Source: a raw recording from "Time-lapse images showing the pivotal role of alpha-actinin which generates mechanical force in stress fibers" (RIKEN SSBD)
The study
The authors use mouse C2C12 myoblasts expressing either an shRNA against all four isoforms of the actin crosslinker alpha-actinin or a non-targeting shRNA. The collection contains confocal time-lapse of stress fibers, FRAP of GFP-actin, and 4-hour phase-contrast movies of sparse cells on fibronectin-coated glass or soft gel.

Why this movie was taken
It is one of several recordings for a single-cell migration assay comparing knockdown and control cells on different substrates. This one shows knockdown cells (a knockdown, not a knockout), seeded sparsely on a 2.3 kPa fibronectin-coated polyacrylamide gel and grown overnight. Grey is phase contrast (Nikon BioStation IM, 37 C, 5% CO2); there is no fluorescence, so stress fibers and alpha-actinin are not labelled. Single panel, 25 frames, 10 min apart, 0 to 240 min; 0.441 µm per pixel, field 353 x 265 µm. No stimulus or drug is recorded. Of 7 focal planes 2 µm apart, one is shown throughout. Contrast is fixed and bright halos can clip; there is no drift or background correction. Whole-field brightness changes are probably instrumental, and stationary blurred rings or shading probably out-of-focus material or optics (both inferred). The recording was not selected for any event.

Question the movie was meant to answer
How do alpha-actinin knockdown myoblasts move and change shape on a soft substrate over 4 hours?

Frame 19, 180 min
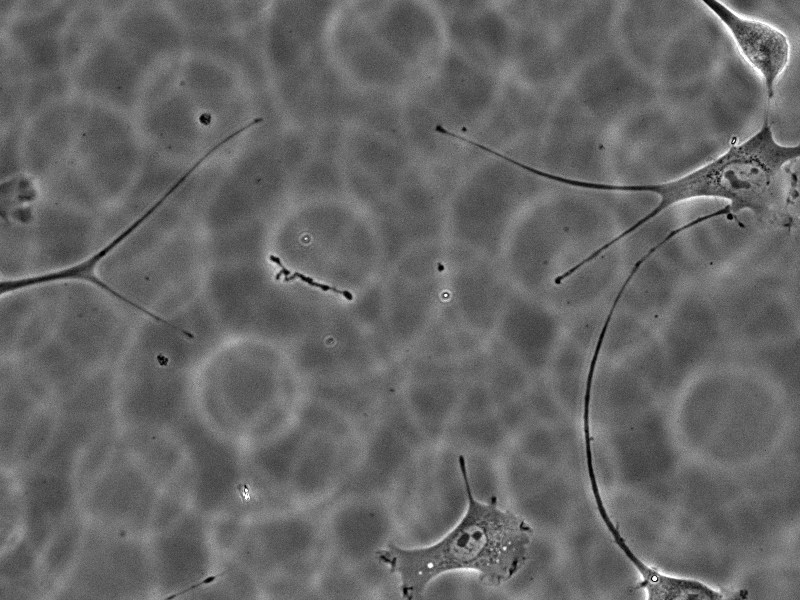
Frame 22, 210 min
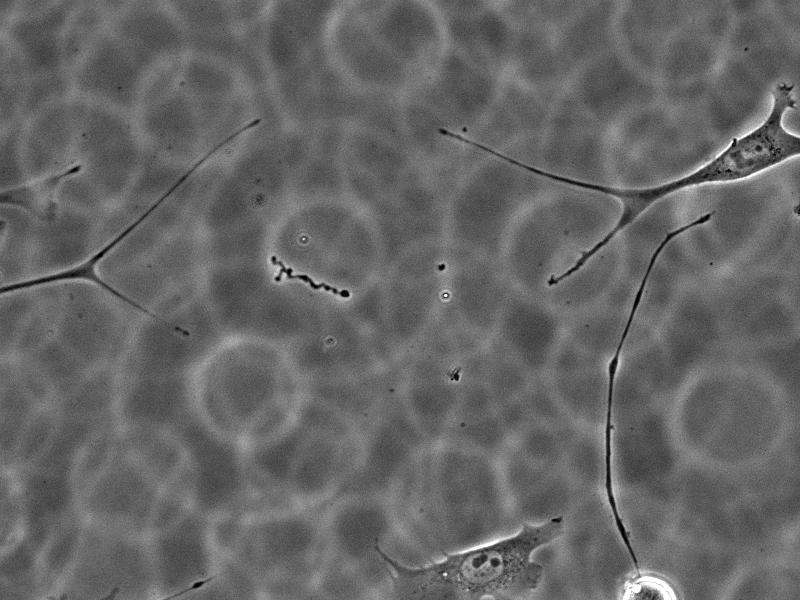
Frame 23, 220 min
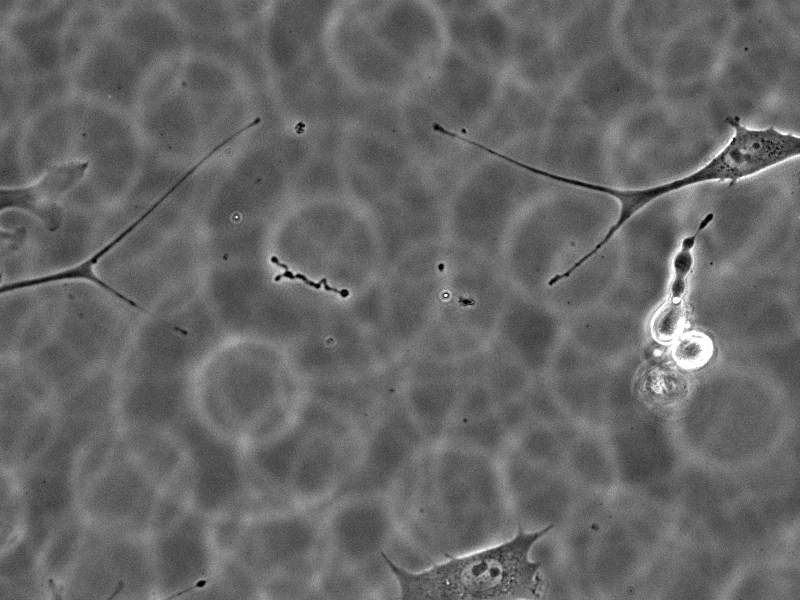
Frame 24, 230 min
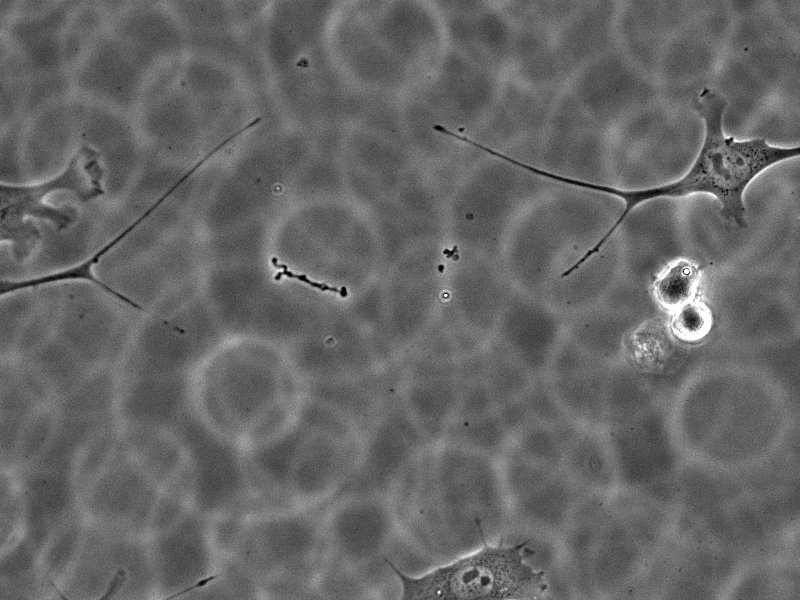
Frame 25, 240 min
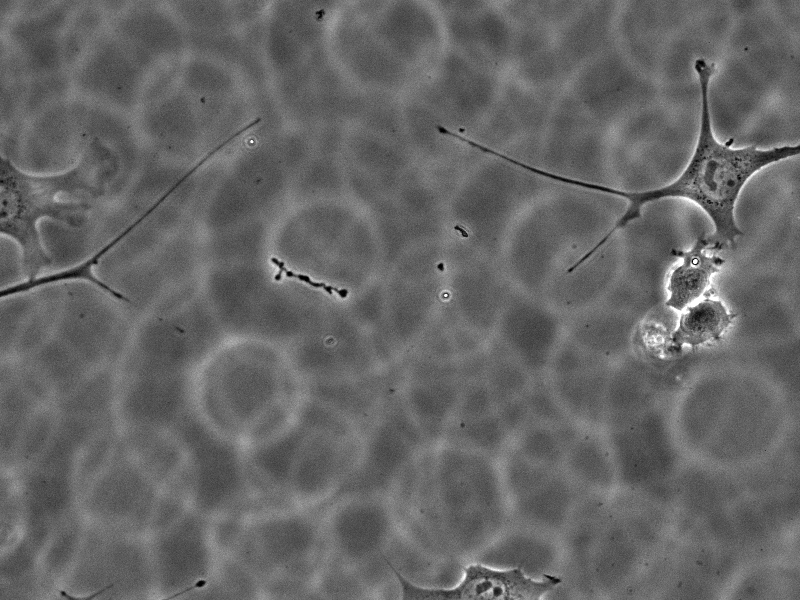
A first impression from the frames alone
A rounded, apparently dividing myoblast is hauled about 110 µm along its one anchored arm, then re-spreads near the old anchor. Seen: a refractile ball sits on a long arm at 210 min; at 220 two lobes lie about 110 µm closer to a nearly fixed arm tip; by 240 both lobes flatten and put out ragged protrusions. Known: rounded mitotic cells usually stay near their footprint on retraction fibers, and a control cell on this gel divided on retained arms, so the retained arm is not specific to knockdown. Inference: one surviving adhesion outlasted all the others and set where the daughters landed, so uneven adhesion loss at mitotic entry could disperse daughters over many cell diameters. Shortening of a stressed arm, myosin contraction, or medium flow swinging a loosely tethered cell could each move it.

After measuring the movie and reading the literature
Dividing myoblast reeled in along one arm
In one of five rounding cells seen, a muscle precursor cell that had apparently begun to divide moved about 120 µm towards the fixed tip of its one visible long arm within ten minutes, then flattened out as two cells near that tip; what pulled or carried it was not tested.

What moved this cell was not tested. No force, chromosome, adhesion or flow label exists, and the move falls between two frames 10 min apart. It is one case: 1 of 5 rounding cells in six movies, and 1 of 3 that could be scored while dividing on a visible retained arm.

An adherent cell entering mitosis usually dismantles its focal adhesions, rounds up and stays over its footprint on retraction fibres, so that its daughters re-occupy the mother's place. The myoblast at the lower right did something more lopsided. It walked out through the bottom edge, leaving a thin arm whose tip stayed below a neighbouring cell. At 210 min it was a bright ball about 24 µm wide on that arm. Ten minutes later two lobes sat 119 µm closer to the tip, and by 240 min both were flattening about 37 µm from it.

The displacement is real. The background shifts by a fraction of a pixel, the tip moves under 2 µm, a bead carried by this cell jumps 129 µm in the same interval, and a single unprojected plane is shown. The arm goes from 179 µm to about 41 µm and swells into a chain of beads. Before the jump it lost curvature, but the body came no closer to the tip.

Division is inferred: the sequence matches two clear control divisions on this gel, although the two lobes' estimated volume is only about 77% of the ball's. The control pairs moved just 18 and 21 µm, one of them with only 4.8 µm on rounding. So the behaviour may be an extreme of an ordinary one, and nothing ties it to alpha-actinin loss. No other movie shows such a haul.

I favour shortening of one surviving arm, about 70%, without choosing between myosin and passive recoil. Flow or a jolt is the serious rival, about 20%. Bed-level debris drifts in a similar direction by 11-33 µm per 10 min, and a long-parked bead came loose during the jump. Against flow alone, the cell moved nearly four times farther than the clump, the freed bead went mainly left, the arm shows no slack, and the pair stopped short of the anchor. My flow statistics failed to give a vector. A granular third body is probably debris, but an abnormal third product is not excluded.

The record does not mention division, and the paper was not found. The nearest work I opened is PMC7614879, on retraction fibres that guide daughters and their severing by Ras; PMC7619237 describes protrusions kept through mitosis. What remains new is the distance, in one under-sampled cell.

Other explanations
1. Medium flow or a jolt alone carried a loosely tethered cell (about 20%). For: one hand-followed debris clump rises 33, 22, 11 µm in successive intervals from 210 min; another moves about 28 µm per 10 min at 180-200 min; a bead parked for over three hours came loose and moved 31 µm in the very interval of the jump. A tall ball may sit in faster flow than bed-level debris. Against: the cell moved 119-129 µm, 3.6-4 times the clump; the freed bead moved mainly left, the cell up and slightly right; the arm shows no slack or buckle at 220 min; the pair stopped short of the anchor. The flow test is inadequate: displacement statistics gave no flow vector.
2. Passive elastic or surface-tension retraction without myosin: equally compatible with the images; a sub-case of the favoured explanation.
3. Not a division, but a sick cell with attached debris (about 8%). For: no nuclear label, third granular body, 77% volume. Against: two similar lobes both re-spread; control sequence.
4. Stage shift, splice, projection or a different cell (under 2%): excluded by background registration, fixed tip, carried bead and single-plane display.
5. Caused by alpha-actinin knockdown: cannot tell. 1 scorable knockdown division against 2 control divisions is no comparison, and controls retain arms as well.

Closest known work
Nearest: PMC7614879 (opened, passages): retraction fibres guide daughters to re-occupy the mother's footprint; oncogenic Ras severs fibres through contractility and daughters leave the footprint with increased displacement. Same: surviving adhesions and contractility affect where daughters land. Differs: MCF10A, many fine fibres cut. Left as new: one cell displaced about 120 µm along a single visible arm.
PMC7619237 (opened, passages): elongated endothelial/mesenchymal-like cells keep long protrusions through mitosis. Same: arms persist. Differs: rounding is evaded; no translocation of a rounded body in the passages read.
PMC7423972 (opened, passages): focal adhesions dismantle at mitotic entry and cells stay loosely held by retraction fibres; no hauling in the passages read.
PMC11347286 (opened, passages): mechanics of this knockdown; no division in the passages read.
PMC4910015, PMC9106588, PMC10165398 (abstract openings only): retraction fibres and spindle axis; adhesion loss at mitotic entry; interphase rounding on partial detachment.

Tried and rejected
Stage drift and repeated frames: rejected. Cell swap: rejected by the carried bead, with template matching failing in frames 19-24 among others. First bead template mislocated and useless. Automatic floater lists and displacement histograms against time-shuffled pairs contaminated by static objects and cell edges: no flow vector, so only a few hand-followed floaters were used. Volume conservation as a division test: 77%, inconclusive. Second rounding cell in the main movie (upper right, 180-190 min) leaves the field by 200 min and cannot be scored. All ten searches used; the paper was not found.

